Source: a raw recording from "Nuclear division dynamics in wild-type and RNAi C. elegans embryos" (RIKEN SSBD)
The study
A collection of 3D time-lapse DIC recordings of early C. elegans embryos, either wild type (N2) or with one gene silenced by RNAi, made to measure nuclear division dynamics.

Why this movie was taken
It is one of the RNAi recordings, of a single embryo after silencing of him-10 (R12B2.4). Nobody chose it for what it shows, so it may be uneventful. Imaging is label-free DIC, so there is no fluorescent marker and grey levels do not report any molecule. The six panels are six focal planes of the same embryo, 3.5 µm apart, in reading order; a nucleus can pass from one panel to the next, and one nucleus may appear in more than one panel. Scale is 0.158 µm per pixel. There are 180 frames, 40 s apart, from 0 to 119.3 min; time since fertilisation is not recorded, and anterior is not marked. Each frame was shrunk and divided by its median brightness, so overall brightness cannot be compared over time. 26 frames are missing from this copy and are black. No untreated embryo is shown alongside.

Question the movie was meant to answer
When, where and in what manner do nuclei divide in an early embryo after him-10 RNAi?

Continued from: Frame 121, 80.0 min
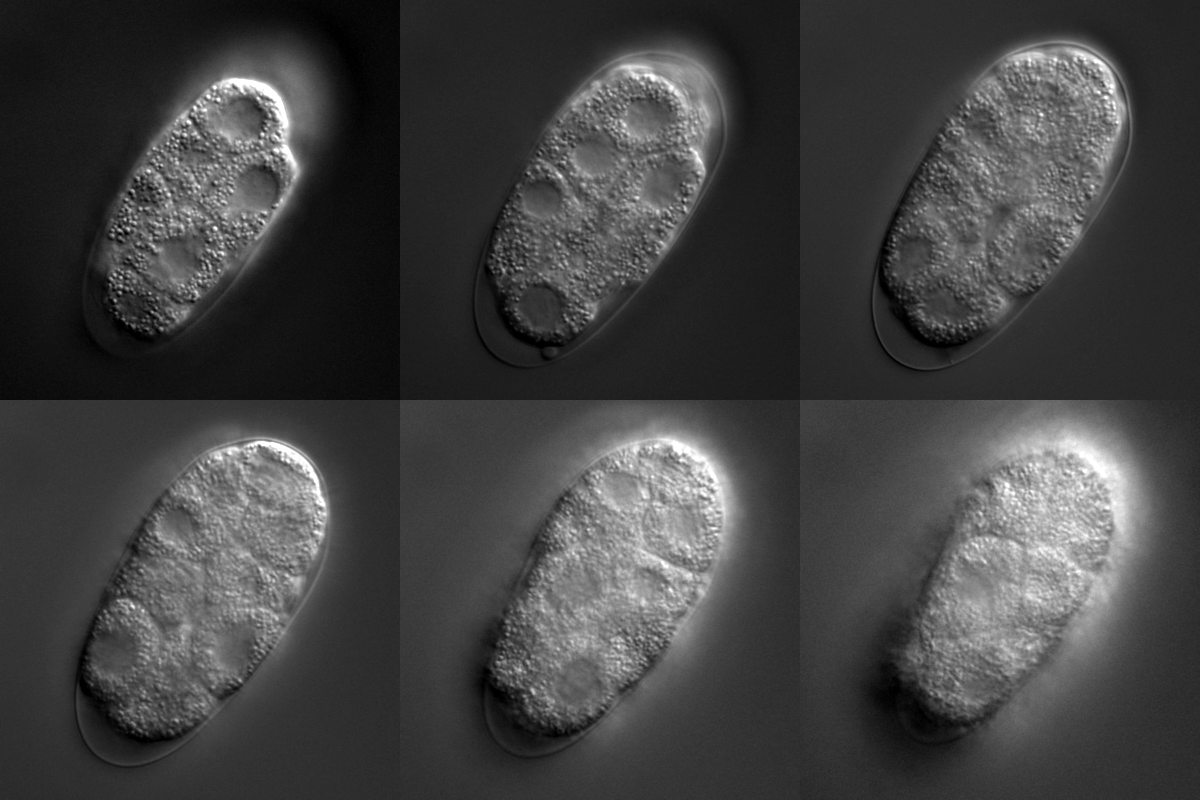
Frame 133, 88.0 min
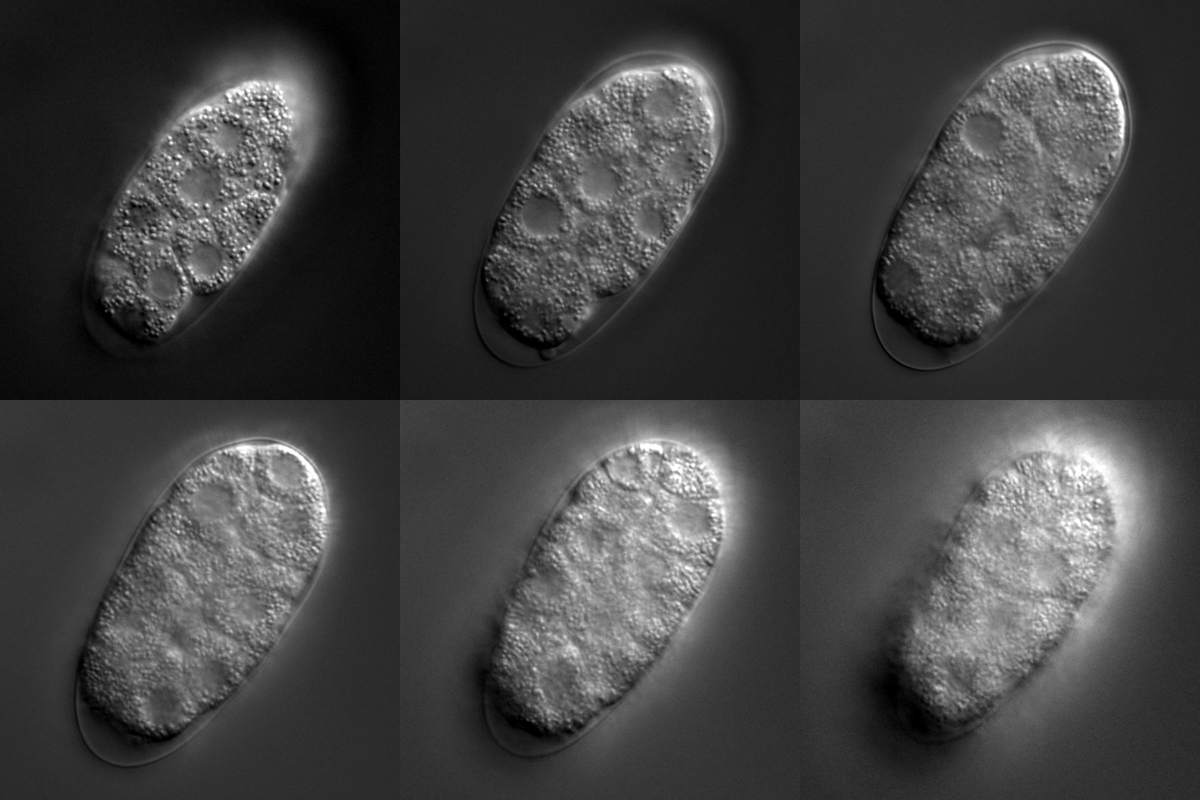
The AB descendants carry out the mitosis they were approaching, and P3 probably completes its own, taking the embryo from about 15 cells to roughly 24. At the anterior end, large nuclei lose their outlines by 82.6 min. By 84.0 min small rounded cells bulge near the shallow surface, and compact nuclei re-form there from about 85 min. The two prominent posterior shallow nuclei also fade, and their rounded cells flatten by 85.3 min as the cleft between them largely disappears, fitting lower cortical tension after cytokinesis. Deep cells lose their sharp curved borders, but their daughters cannot all be counted.

Two nuclei along the opposite flank stay intact and become crisper, so these probably P1-derived cells remain in interphase. At the posterior tip, a new border crosses the presumed P3 territory by about 82.6 min, soon after its nucleus faded, and by 86.6 min a compact nucleus lies there with a fainter one in a deeper plane. P3 has therefore probably produced D and P4, although a neighbouring AB division could explain part of the new border.

Cleavage again follows breakdown within minutes. The clearest daughters show single nuclei, so a gross him-10 defect remains unsupported; smaller segregation errors are not excluded.

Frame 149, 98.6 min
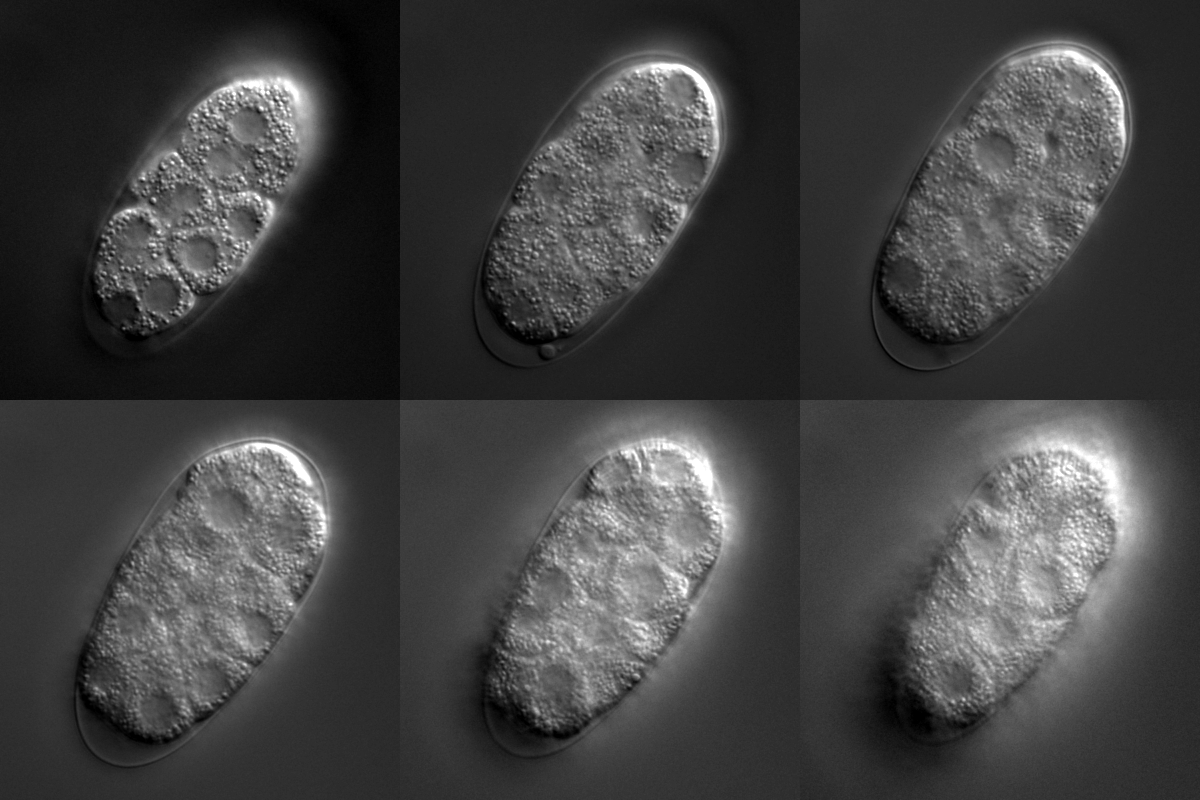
Two cells, probably MS daughters, divide while most AB descendants rebuild their nuclei, taking the embryo to roughly 26 cells. One crisp nucleus lies centrally in the shallow planes at 90.0 min. By 95.3 min its cell holds an elongated, yolk-poor spindle region, by 96.6 min a rounded daughter has separated toward the flank, and by 98.6 min two nuclei have re-formed. The flank nucleus noted earlier also fades by 95.3 min. A rounded cell bulges above it and later shows a faint nucleus; a disc that appears deeper along the same flank at about 97 min may be its sister.

Two posterior nuclei stay large and intact, fitting the slow E daughters. In wild type these cells lengthen their cycle and start to internalise at the 26-cell stage (PMC3583717). The shallower one has begun to shift away from the flank, by some 2-3 µm, which fits that stage but is too little to prove ingression.

Anterior AB-derived nuclei enlarge as single round discs, and deep nuclei sharpen, supporting completion of the previous round. A small irregular clear area in a middle plane is more likely a space between cells than a micronucleus: it lies centrally, where cell borders meet, and a similar gap was there at about 92.6 min, before these divisions. No arrest is evident.

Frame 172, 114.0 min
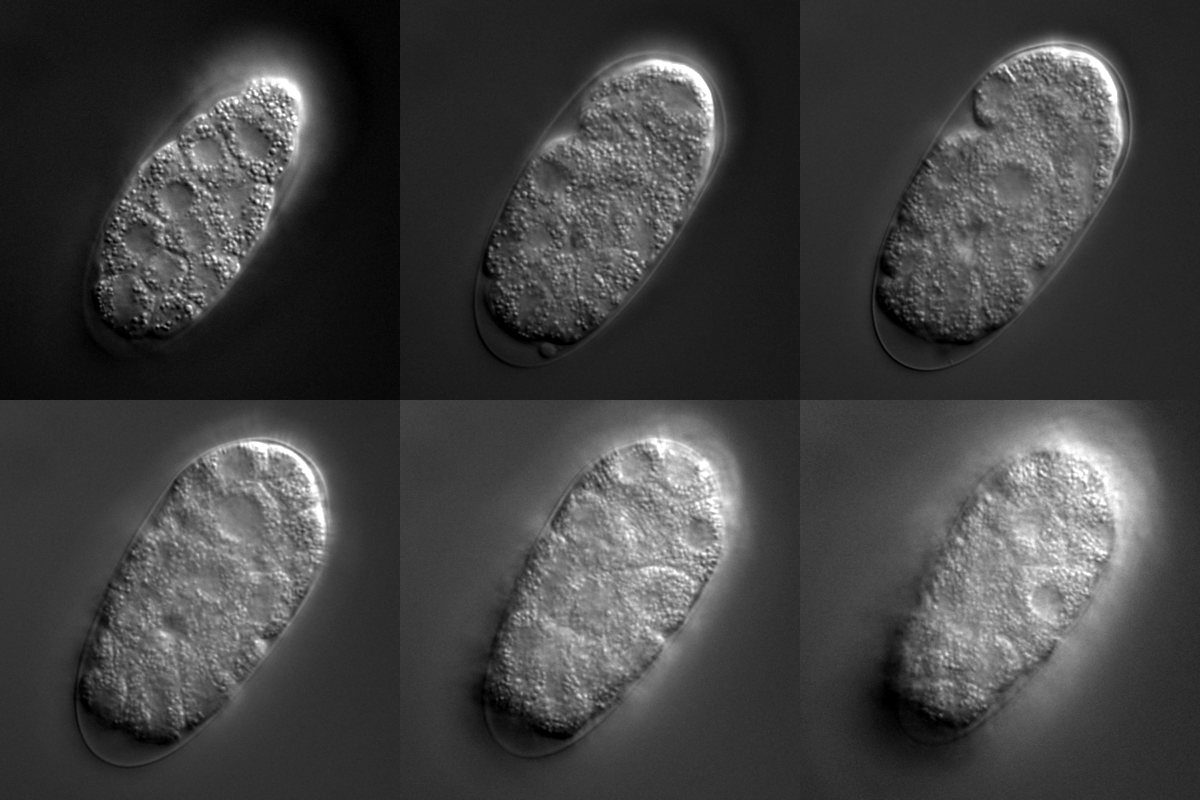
The two probable E-daughter nuclei move inward, as expected at the start of gastrulation, while most AB descendants grow their nuclei and enter another mitosis. Between 98.6 and 114.0 min the shallower E nucleus shifts about 5 µm away from the flank and the deeper one about 3 µm; both stay large and round. A dent opens at that flank from about 100 min and becomes a deep cleft by 111-114 min. A small cell at its posterior lip, by position probably P4, shows its own nucleus from about 105 min to the end of this interval, so mitotic rounding of that cell does not explain the cleft. Ingression is the better reading: in other work Ea and Ep contract apically while neighbours, including P4, extend over them (PMC3583717). The apical surfaces and actomyosin are not resolved here.

Anterior nuclei stay round until about 108.6-111.3 min, but by 114.0 min most have faded, leaving diffuse or elongated yolk-poor areas, probably spindles. This comes nearly 30 min after the previous AB round, against roughly 20 min before. In wild type AB cycles also lengthen, through a longer intermitotic phase (PMC4309120).

On the opposite flank a presumed C-derived nucleus is lost by 102.6 min, a notch appears by about 104.6 min and softens as compact nuclei return, so a C descendant has probably divided. No gross segregation failure is evident; the AB outcome is still pending.

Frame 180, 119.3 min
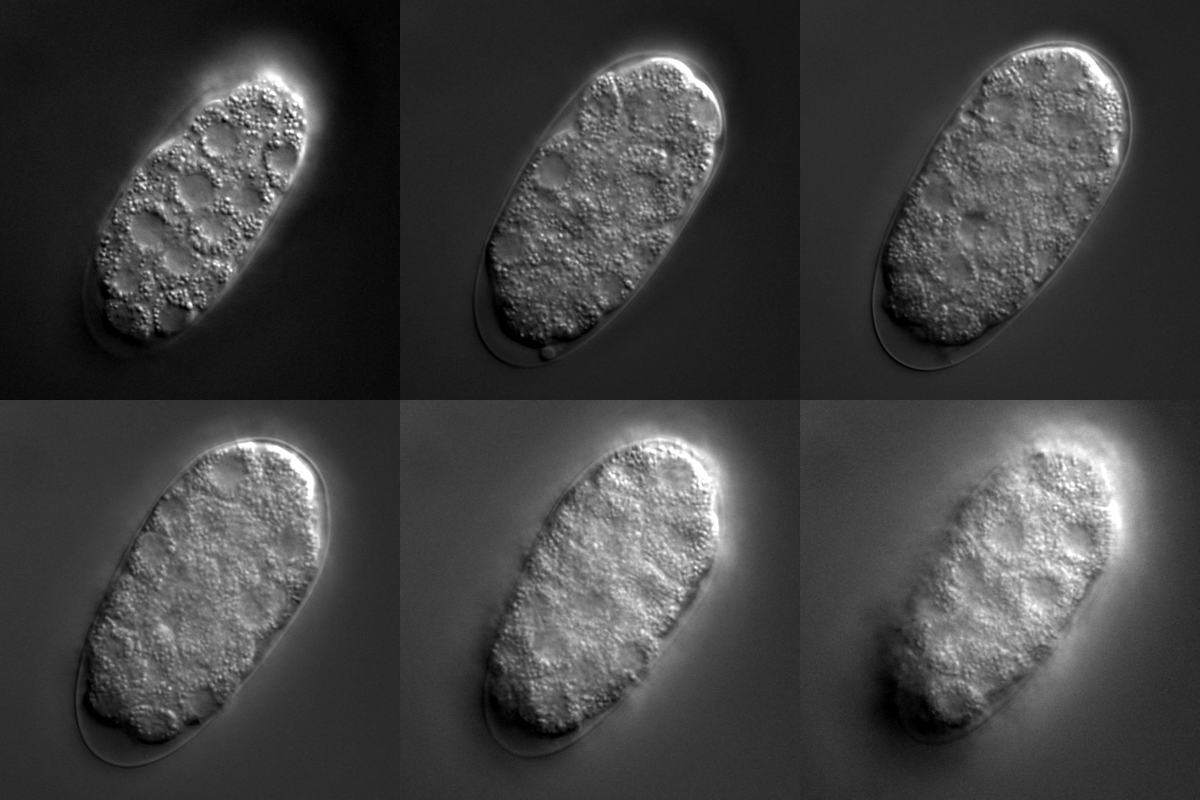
Most AB descendants finish their mitosis and begin rebuilding nuclei, and the E daughters enter mitosis away from the surface, probably taking the embryo past 40 cells, although an exact count is impossible. By 116.6 min small rounded cells bulge at the anterior end, and by 119.3 min single, compact nuclei stand clear in many shallow cells. Deep cells lose their curved borders as neighbouring round nuclei emerge, consistent with cytokinesis followed by relaxing cortical tension.

The two probable E-daughter nuclei elongate or blur by 115.3 min and are gone by 116.6 min, leaving diffuse yolk-poor areas deep to the flank, so their delayed mitosis has probably begun. The adjacent cleft narrows and has nearly closed by 119.3 min. The small cell on its lip keeps its nucleus to at least 118.6 min and has moved into shallower planes. Together with the earlier inward movement, this suggests that the E daughters were being covered by neighbours before they entered mitosis, although complete internalisation is not resolved. Whether their division finishes lies beyond the recording.

The recording ends with this broad AB division wave nearly complete, without visible arrest or conspicuous fragmented nuclei. Either knockdown was weak or any him-10 segregation errors were too small to resolve; DIC cannot distinguish these.

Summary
The early embryo divides rapidly on maternal supplies, and its spindles set how cells are partitioned. The zygote relaxed its pseudocleavage furrow and joined its pronuclei (0-2.7 min), centred and turned them (about 4 min), lost their envelopes (about 6.7 min) and cleaved unequally into AB and P1 (9.3-12.7 min). AB furrowed from 26.0 min and P1 by 30.0 min. The AB lineage then divided in broad synchrony at about 43-45, 61-64, 82-85 and 114-117 min. EMS (49 min) preceded P2 (51-52 min); MS and E divided near 71 min, C at 75-76 min and P3 probably at 80-83 min. Two probable E daughters moved inward from about 90-100 min, beneath a flank cleft, and entered mitosis at 115-117 min.

In each resolved round the nucleus swelled, lost its outline, was replaced by a yolk-poor spindle region and re-formed singly in each daughter. Cells rounded for division, then spread against neighbours, probably as cortical tension fell and adhesion took over. The embryo probably passed 40 cells by 119.3 min. Lineage names rest on position and timing.

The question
The movie answers this partly. It shows when and where nuclei divide, clearly to about eight cells: 9.3-10.0 min (zygote), 26.0-30.0 min (AB, P1), 43-52 min (AB daughters, EMS, P2). Later lineages are increasingly uncertain because planes overlap and frames are missing. As for manner, nuclear fading leads to cleavage in about 2-4 min where well sampled, and daughter nuclei look single (34.7, 54.7, 71.3 min), so neither long arrest nor gross missegregation is evident. DIC does not resolve chromosomes, and small losses, bridges or early pole separation could be missed. The other him-10 recording keeps a division rhythm close to three wild-type recordings of the collection. With no measure of knockdown, normal-looking divisions do not show that HIM-10 is dispensable; weak depletion is a good alternative.

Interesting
1. The AB cycle stays near 18-21 min for three intervals, then reaches about 30 min (82-85 to 114-117 min). The same lengthening appears in three wild-type recordings, from about 17-18 to 25-26 min, so it is probably normal developmental slowing rather than damage. What differs is the tempo, roughly a fifth slower here. Since the other him-10 embryo is not slow, temperature or embryo-to-embryo variation is likelier than kinetochore loss. Confidence is moderate, because the comparison uses a whole-embryo measure of round nuclei. Film both genotypes side by side at one temperature, with a PCNA reporter.

2. The two probable E daughters lose their nuclear outlines only at 115-117 min, about 44 min after E divided, after their nuclei have moved inward by some 6-9 µm since about 85 min. In wild type they are the first cells to gain a G2 phase (PMC9641140) and begin internalising at the 26-cell stage (PMC3583717), so this delay and order look normal. The inward movement is fairly certain; complete covering is not, because membranes blur in depth. Image an *end-3* reporter with membrane and myosin markers.

3. A small irregular clear area at 98.6 min is more likely a gap between central cells than a micronucleus, since a similar gap was there before those divisions. Confidence is low to moderate. Mild missegregation would need histone-GFP with a nuclear-envelope marker across graded HIM-10 depletion, measuring HIM-10 in the same embryos.

